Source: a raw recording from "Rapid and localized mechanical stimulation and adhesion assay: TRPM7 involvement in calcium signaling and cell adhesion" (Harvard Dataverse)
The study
The authors built a device that vibrates a soft gel next to a cultured human umbilical vein endothelial cell (HUVEC) and recorded intracellular calcium. One series varies the gel coating; another compares siRNA against the ion channel TRPM7 with non-targeting siRNA.

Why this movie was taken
It is one of many single-field recordings in the coating series. Here the 20 kPa polyacrylamide gel had 5% of the normal fibronectin and no crosslinker; no siRNA. Left: DIC. Right: same field, YPet/ECFP ratio of the Cameleon FRET sensor (higher = more calcium), log scale: blue <=1.5, cyan 2.0, green 2.7, yellow 3.7, red >=5. Brightness follows sensor fluorescence; colour in dim areas is unreliable. Widefield, 40x; pixel size not recorded (about 0.4 µm, inferred). 22 unevenly spaced frames over 464 s: 1-5 every 30 s (0-120 s), 6 at 249 s, 7 at 254 s, then every 10 s to 374 s (frame 19), then every 30 s. In the 120-249 s gap a glass probe was set on the gel about 6 µm from the cell edge, vibrated briefly (about 207 Hz) and lifted. The vibration was not filmed and the probe position was not logged. Fluorescence was smoothed and background-subtracted, without bleach or drift correction.

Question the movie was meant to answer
Does the calcium ratio differ before and after the vibration on this coating, and if so where and for how long?

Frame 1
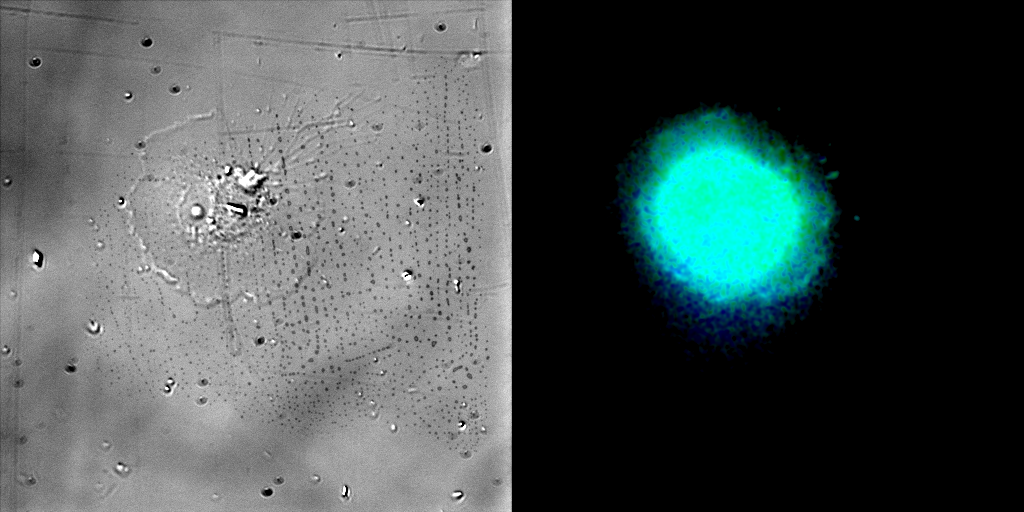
This is a single human endothelial cell, the kind that lines vessels and feels forces through its attachments. Integrins grip fibronectin on the gel and connect it to actin. In other work, pulling on these links can open calcium-permeable membrane channels or trigger release from the endoplasmic reticulum, after which pumps return cytosolic calcium to its low resting level. Cameleon reports this: calcium-bound calmodulin folds onto its partner peptide, bringing ECFP and YPet together and raising the ratio. The experiment will shake the gel beside the cell. With only 5% of the normal fibronectin and no crosslinker, it asks whether sparse, probably weak anchorage still transmits enough force to raise calcium.

The cell has not yet been stimulated and appears to be at rest. The ratio is near 2 and nearly even across the thick centre, with no hot spot or wave, though one frame cannot establish a steady baseline. The cell is spread, with a round nucleus and prominent nucleolus, granular perinuclear cytoplasm, and a raised, probably ruffling margin on the nuclear side. Thin fibres on the opposite side may be retraction fibres. Sensor signal fades in the thin periphery, so the apparent ratio differences there cannot be read as calcium gradients.

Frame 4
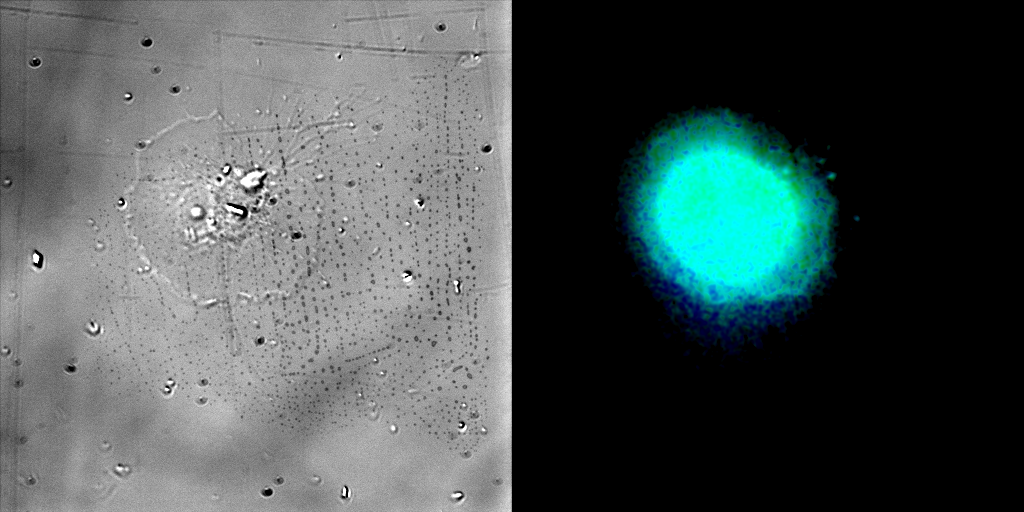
The cell holds a steady resting calcium level while its edge and interior keep moving. The Cameleon ratio stays near 2.1 across the thick centre in all four frames so far, with only slight shifts in shade and no spike, wave or lasting hot spot. Influx and store leak are therefore probably balanced by calcium pumps. These frames span about 90 s on the stated acquisition schedule, so brief transients between them could have been missed.

The margin on the nuclear side remodels: the thick ruffle seen at first flattens, and the ridge moves outward over the gel by roughly 1.5 µm (pixel size inferred), while another fold thickens farther round the edge. This probably reflects actin-driven protrusion and ruffling that travels along the margin, which needs no cell-wide calcium rise. Perinuclear granules, perhaps vesicles or mitochondria, rearrange beside the nucleus, whose outline becomes less distinct; a small focus change could contribute. The cell remains spread, so its sparse anchorage is holding. The baseline now looks stable, but it does not yet test the response to vibration.

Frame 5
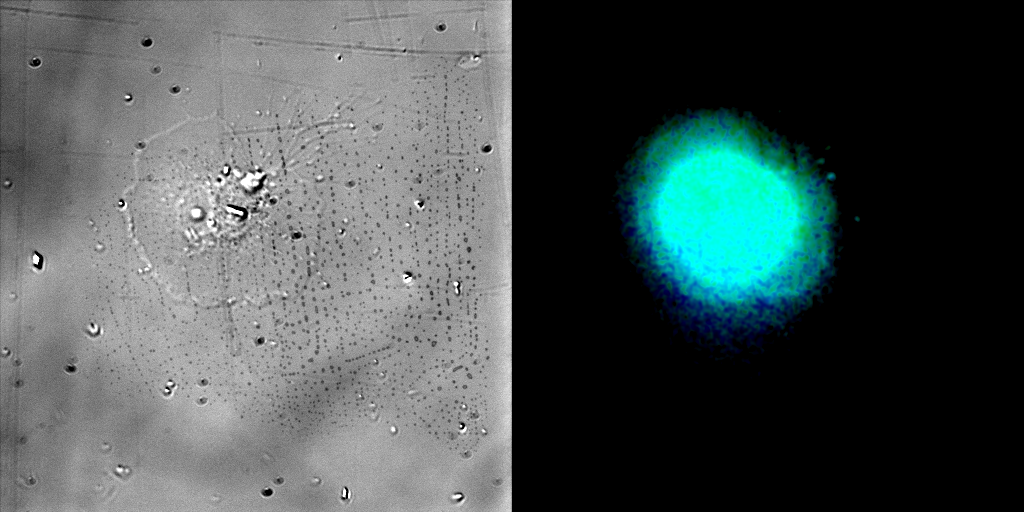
The cell reaches the end of its unstimulated baseline without a calcium response. On the stated schedule this fifth frame falls at 120 s, the last before the probe is placed and the gel vibrated. The Cameleon ratio across the thick centre remains near 2, with no hot spot or front spreading from an edge. It has changed by less than 2% over the baseline, so calcium is not falling and bleaching of YPet is too small to matter here. Calcium entry and store leak are probably still matched by pumping.

The cell's margin stays almost in place while its ruffling shifts: the raised ridge strengthens directly beside the nucleus and fades on the stretches to either side. Actin-driven folds are probably still forming and flattening from place to place. A focus change would not strengthen one stretch while weakening its neighbours. The cell stays spread, so its sparse attachments still hold it at rest. Whether they can pass on vibration strongly enough to raise calcium remains untested.

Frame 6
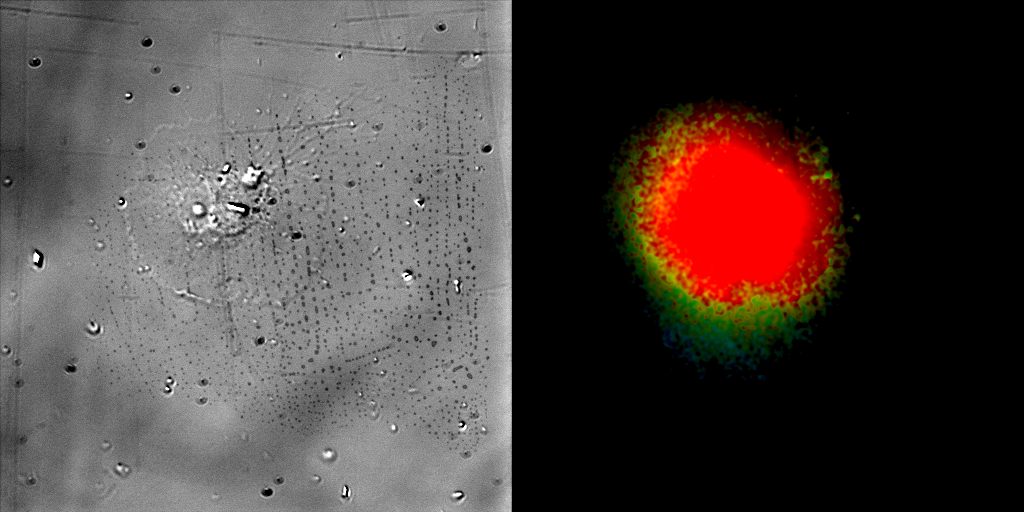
The cell now has a large calcium rise throughout its thick centre. On the stated schedule this is the first frame after stimulation (249 s). The Cameleon ratio has jumped from near 2 to at least 5 over nearly all of the centre, where the scale clips, and to about 4.5 on the flank nearest the nucleus. YPet bleaching would lower the ratio, so it cannot explain this. The onset was lost in the unfilmed gap, so the starting point is unknown.

Force through the attachments probably opened membrane channels. With a closely related vibration device, chelating external calcium abolished the response in most HUVECs, and blocking store release or phospholipase C confined it near the probe (PMC3203865). Spontaneous firing or a quickly resealed tear could also fit; static stretch by hand gave no response in that study, which argues against contact alone.

The cell stays spread and keeps its sensor, which argues against gross rupture. Its edge has changed locally: the ruffle beside the nucleus has faded, and a quarter-turn round the margin a bright fold now borders a newly wrinkled patch where sensor signal is indented. That patch may mark where the gel pulled hardest, though probe position was not logged. The nucleolus has also moved about 1 µm over the gel during the gap.

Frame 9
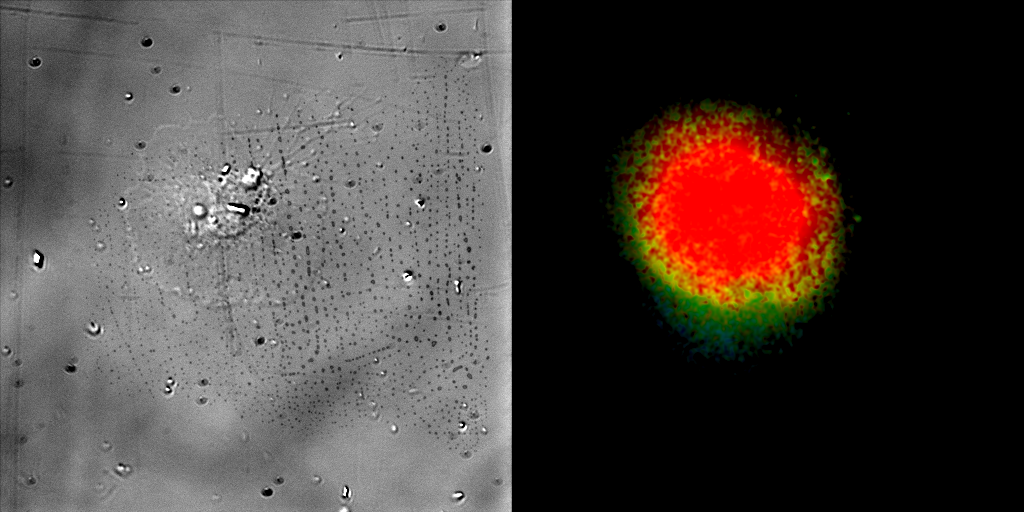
The cell's calcium climbs a little further and then begins to come down. On the stated schedule these frames span about 25 s (249 to 274 s). Five seconds in, the flank nearest the nucleus, which had lagged below the clip, reaches a ratio of about 5. Calcium was probably still filling in there, by late diffusion, store release or entry, although the weak sensor signal on that flank and a slight mismatch between the two fluorescence images could add to the difference.

By 264 s the ratio is slipping at the borders, and by 274 s the thick centre is mottled just under 5. Plasma-membrane and ER pumps are probably now outpacing influx and release. The centre may have started falling earlier, hidden by clipping. The level is still far above the resting 2, so this is a sustained response, not a brief spike.

The cell stays spread. The bright fold at its margin flattens, probably by actin remodelling, while the wrinkled patch next to it remains. The onset of recovery argues against an unsealed membrane tear.

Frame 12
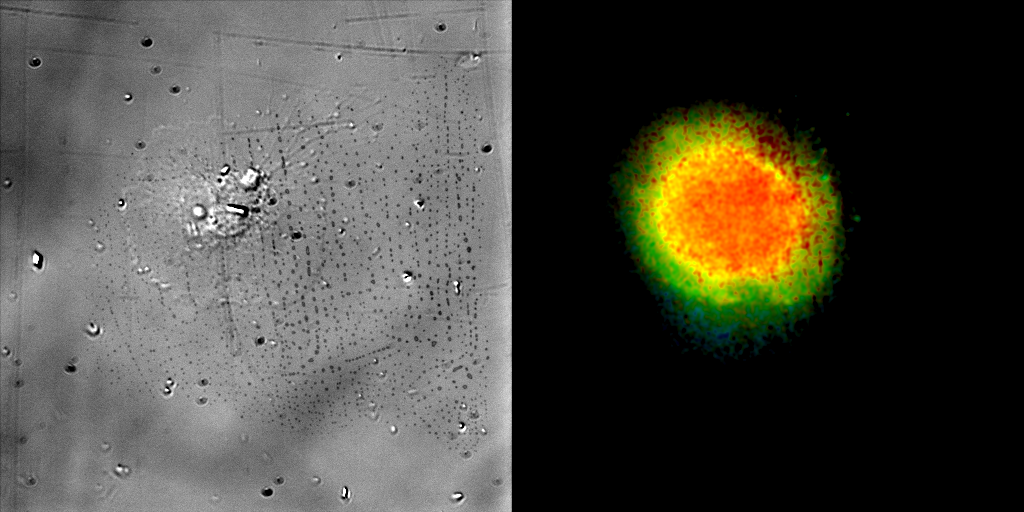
The cell is steadily clearing calcium and has regained only part of the way to rest. On the stated schedule these frames run from 274 to 304 s. The Cameleon ratio over the thick centre falls at every step, from about 5 to a little over 4, with no second rise. Plasma-membrane and ER pumps are probably outpacing a shrinking influx or store release. Bleaching may add slightly, but the nearly flat baseline makes it a poor explanation. If the sensor was near saturation, calcium itself may have fallen faster than the ratio.

The flank nearest the nucleus, last to reach the clip, is now among the first to fall, to about 3.7, while the opposite part of the centre stays higher. That flank may have peaked lower or cleared faster, though its weak sensor signal limits the comparison.

The cell stays spread, and a short stretch of its margin on the nuclear side thickens into a small ridge, perhaps local actin-driven folding. Continued recovery further weakens the membrane-tear explanation, unless a tear resealed.

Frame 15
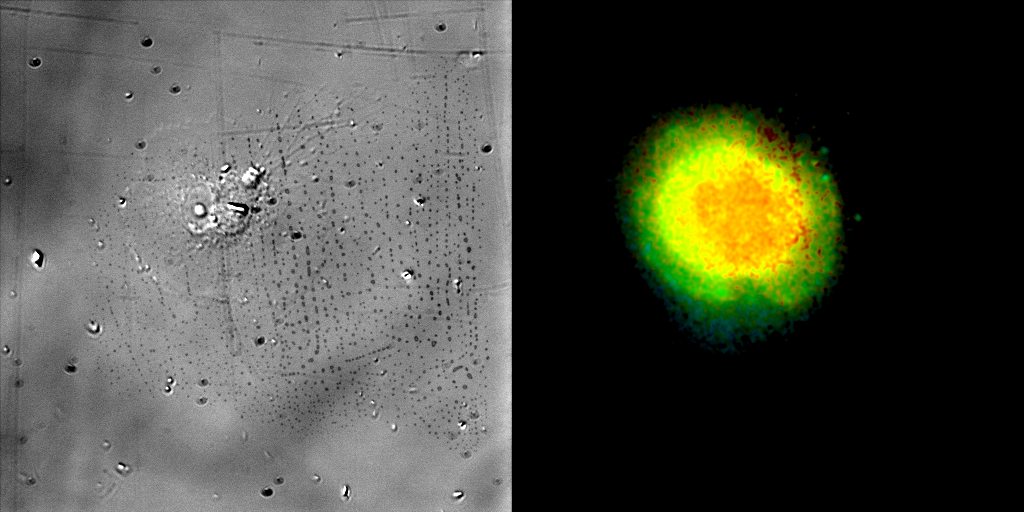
The cell is still recovering, somewhat more slowly and unevenly. On the stated schedule these frames run from 304 to 334 s, and the Cameleon ratio over the thick centre goes from a little over 4 to about 3.8, a loss of about 10% in 30 s. It is still nearly twice its resting level 85 s after the first post-vibration frame. Pumps are probably working against continuing entry or store leak. A sensor close to saturation could also flatten the decline; Cameleons release calcium within seconds (PMC4235368), so slow unbinding is a poor explanation.

The fall is not smooth. The ratio is already just under 4 at 314 s, climbs about 8% for one frame at 324 s, mainly in the part of the centre away from the nucleus, then drops below its 314 s level by 334 s. A brief local release or influx could do this, but a mismatch between the two fluorescence images or their background could contribute, so one frame does not establish a second calcium signal. The flank nearest the nucleus ends among the lowest, near 3.2.

The cell stays spread; its nuclear outline sharpens and nearby margin fades, possibly through a focus change.

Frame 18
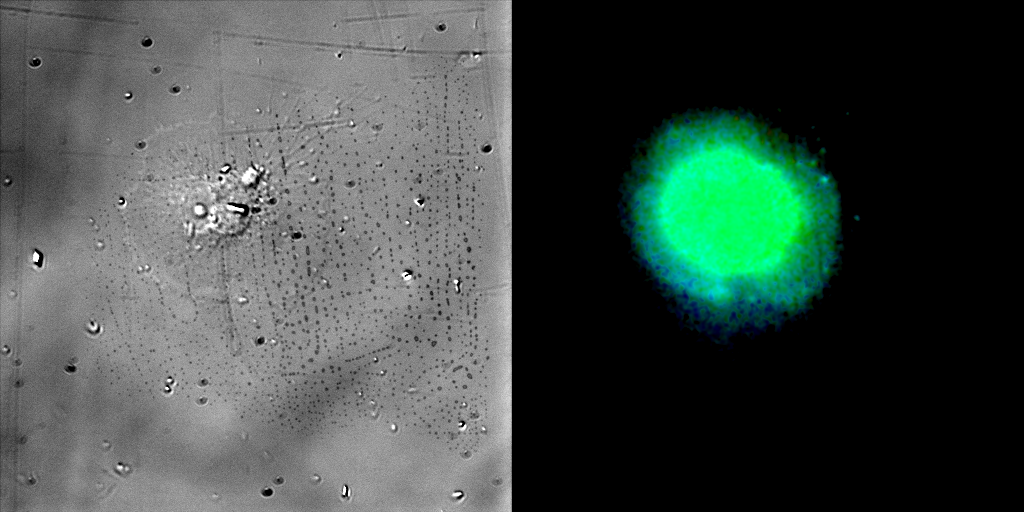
The cell now clears calcium much faster. On the stated schedule these frames run from 334 to 364 s. The Cameleon ratio over the thick centre drops from about 3.8 to about 3.0 in the first 10 s, then to about 2.5 and finally about 2.4. Pumps are probably outpacing a residual entry or release that has now closed down, and the drop shrinks as calcium nears rest. A sensor leaving saturation could also make the fall look abrupt.

The nuclear flank still leads at 344 s, but by 364 s the centre is nearly even, with no second rise. The ratio remains above its resting 2.1, 115 s after the first post-vibration frame.

The cell stays spread. In the last frame its thin margin and retraction fibres sharpen while the nuclear outline blurs, more likely a focus shift than remodelling. The indented, wrinkled patch at the margin persists although most of the calcium rise has gone, so that local change in the cell's edge outlasts the signal.

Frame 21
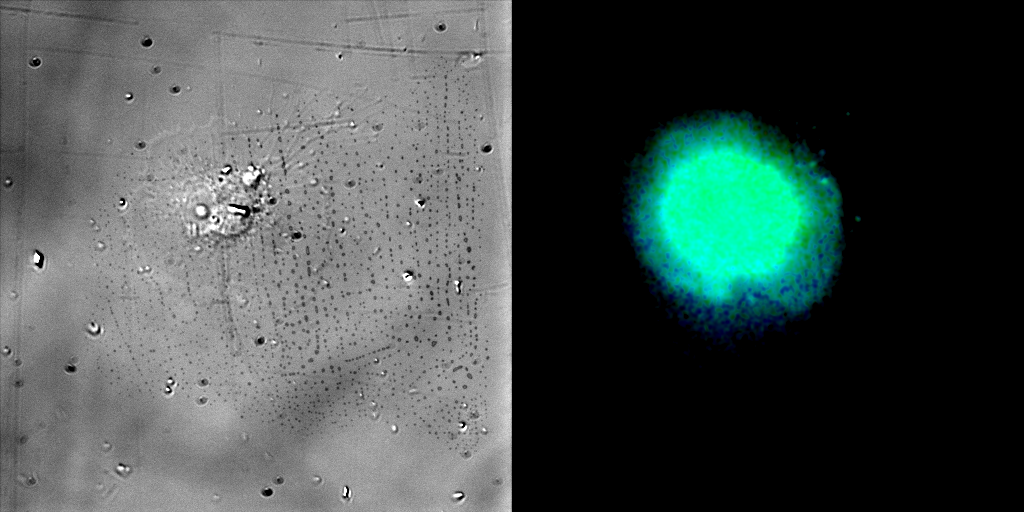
The cell is finishing its recovery, with calcium settling towards rest ever more slowly. On the stated schedule these frames run from 364 to 434 s. The Cameleon ratio over the thick centre goes from about 2.4 to 2.3 in the first 10 s, then to about 2.2 over the next minute, with no second rise. Pumps probably slow as calcium approaches the level where residual leak balances them. Some of this last small drop could be bleaching, so the true return to rest may be less complete than the ratio suggests.

The nuclear flank reads slightly lower than the rest of the centre, but it did so before stimulation too, so this no longer shows a difference in recovery. The ratio is still about 6% above rest 185 s after the first post-vibration frame, and the near-complete return makes lasting membrane damage unlikely.

The cell stays spread with its retraction fibres in place. Its thin margin looks scalloped and finely folded, and on one side of the nucleus it draws in by about 1 µm while the nucleolus moves about 0.4 µm over the gel. A slow, local pull by the cytoskeleton could do both, now that calcium is close to rest.

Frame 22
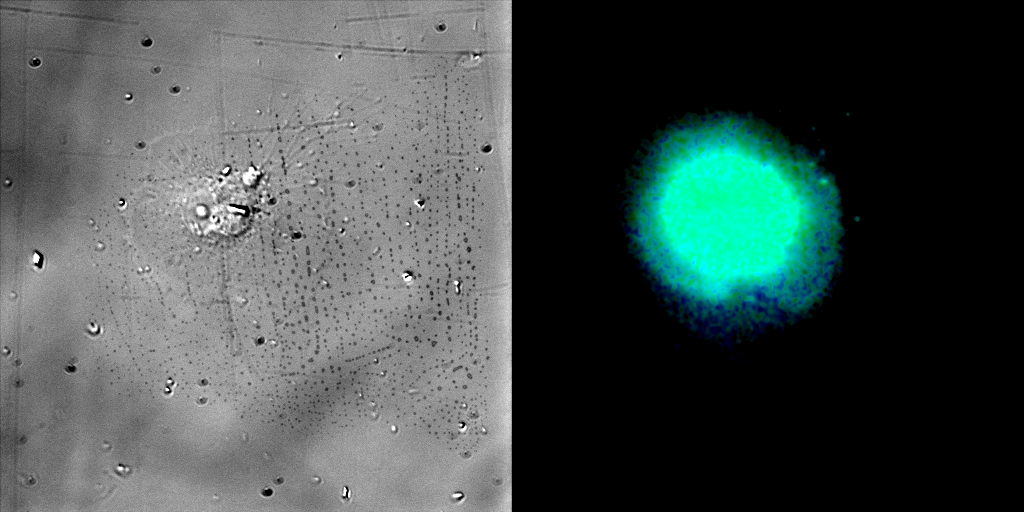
The cell is now almost back at its resting calcium level. Over this last 30 s the Cameleon ratio in the thick centre slips only from about 2.19 to about 2.15, still 4 to 5% above rest, with no second rise. Pumps have probably nearly come back into balance with leak, although bleaching could account for a drop this small. The cell stays spread. Its scalloped margin looks smoother, and the nucleolus keeps creeping over the gel.

Calcium therefore does differ before and after stimulation: the ratio more than doubled throughout the thick centre, stayed nearly twice resting or more for 85 s after the first post-vibration frame, and was near rest by 215 s. Sparse fibronectin did not prevent a strong, reversible response in this cell, though of three other recordings on this coating only one shows such a rise in the thick centre. The two that do not rise had the same pause and probe handling, so those steps need not raise calcium. With the onset unfilmed and no probe-only control here, the movie cannot show where the signal began, which channels or stores supplied it, or whether vibration triggered it.

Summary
This endothelial cell holds its resting calcium by balancing leak from outside and from the endoplasmic reticulum against pumping. With a closely related vibration device, the HUVEC response needed external calcium, and spread across the cell through store release (PMC3203865). Before stimulation (0 to 120 s) the Cameleon ratio stayed near 2.1 across the thick centre while ruffles moved along the margin. At 249 s, after the unfilmed stimulation, the ratio was at least 5 in most of the centre, and the nuclear-side flank filled in by 254 s. A wrinkled, indented patch had also appeared at one margin. From 264 to 274 s calcium began to fall, with pumps probably outpacing influx and release. The ratio was a little over 4 at 304 s and about 3.8 at 334 s, fell abruptly to about 3.0 by 344 s, reached about 2.4 at 364 s, and was about 2.15 at 464 s. The cell stayed spread and kept its sensor, so lasting membrane damage is unlikely. These are schedule times; the evenly spaced labels differ.

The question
The movie answers this partly. That calcium differs is clear: the ratio was steady at 2.05 to 2.08 in frames 1-5 and at least 5 in frame 6, a change too large and in the wrong direction for bleaching. The rise involved the whole thick centre, but its origin is unknown and the thin margin is too dim to read. Calcium stayed nearly twice resting or more through frame 15 (334 s), dropped in frames 16-18 and was 4 to 5% above rest in frame 22. The response therefore lasted at least 85 s near that level and about 215 s to near-recovery; unfilmed time adds to both. Clipping hides the peak. Of three other recordings on this coating, one shows a similar rise and two show none in the thick centre, as does one cell on an uncoated gel; so probe handling and the pause need not raise calcium. But one fully coated cell fired to nearly 5 in a single frame before any stimulus. One cell without a probe-only control therefore cannot prove vibration was the cause or compare coatings.

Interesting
1. The cell's recovery slowed and wavered from 304 to 334 s, with a one-frame rise of about 8%, then the ratio fell by 22% in 10 s. A residual influx or store release may have shut off, although sensor desaturation could exaggerate the step. The other responding cell on this coating also had a shoulder before its later fall. Confidence is moderate for the step and low for the cause. Removing external calcium or blocking IP3 receptors during the shoulder, with a lower-affinity sensor, would test this.

2. The flank nearest the nucleus reached the clip last and was among the first to recover. It could be farther from the calcium source, or have less store release or faster clearance. Confidence is low, because signal there is weak, it also reads slightly low at rest, and a sub-pixel image mismatch would add to the difference. Fast imaging through vibration with a logged probe position, plus ER labelling, would test this.

3. The cell's mechanics changed across the unfilmed gap. The nuclear-side ruffle, at its strongest in the last baseline frame, lost about half its contrast and did not return, while debris on the gel stayed almost equally sharp. A wrinkled patch with an indented sensor signal formed at one margin and lasted to the end. The nucleolus, still until then, moved about 1 µm over the gel in the gap and nearly 2 µm by the end (pixel size inferred). Gel strain or calcium-driven contractility may contribute, but the slow late movement occurred as calcium returned to rest. Confidence is moderate for the changes and low for the cause. Actin imaging and traction measurements, with myosin inhibition or calcium buffering and unstimulated controls, would test this.

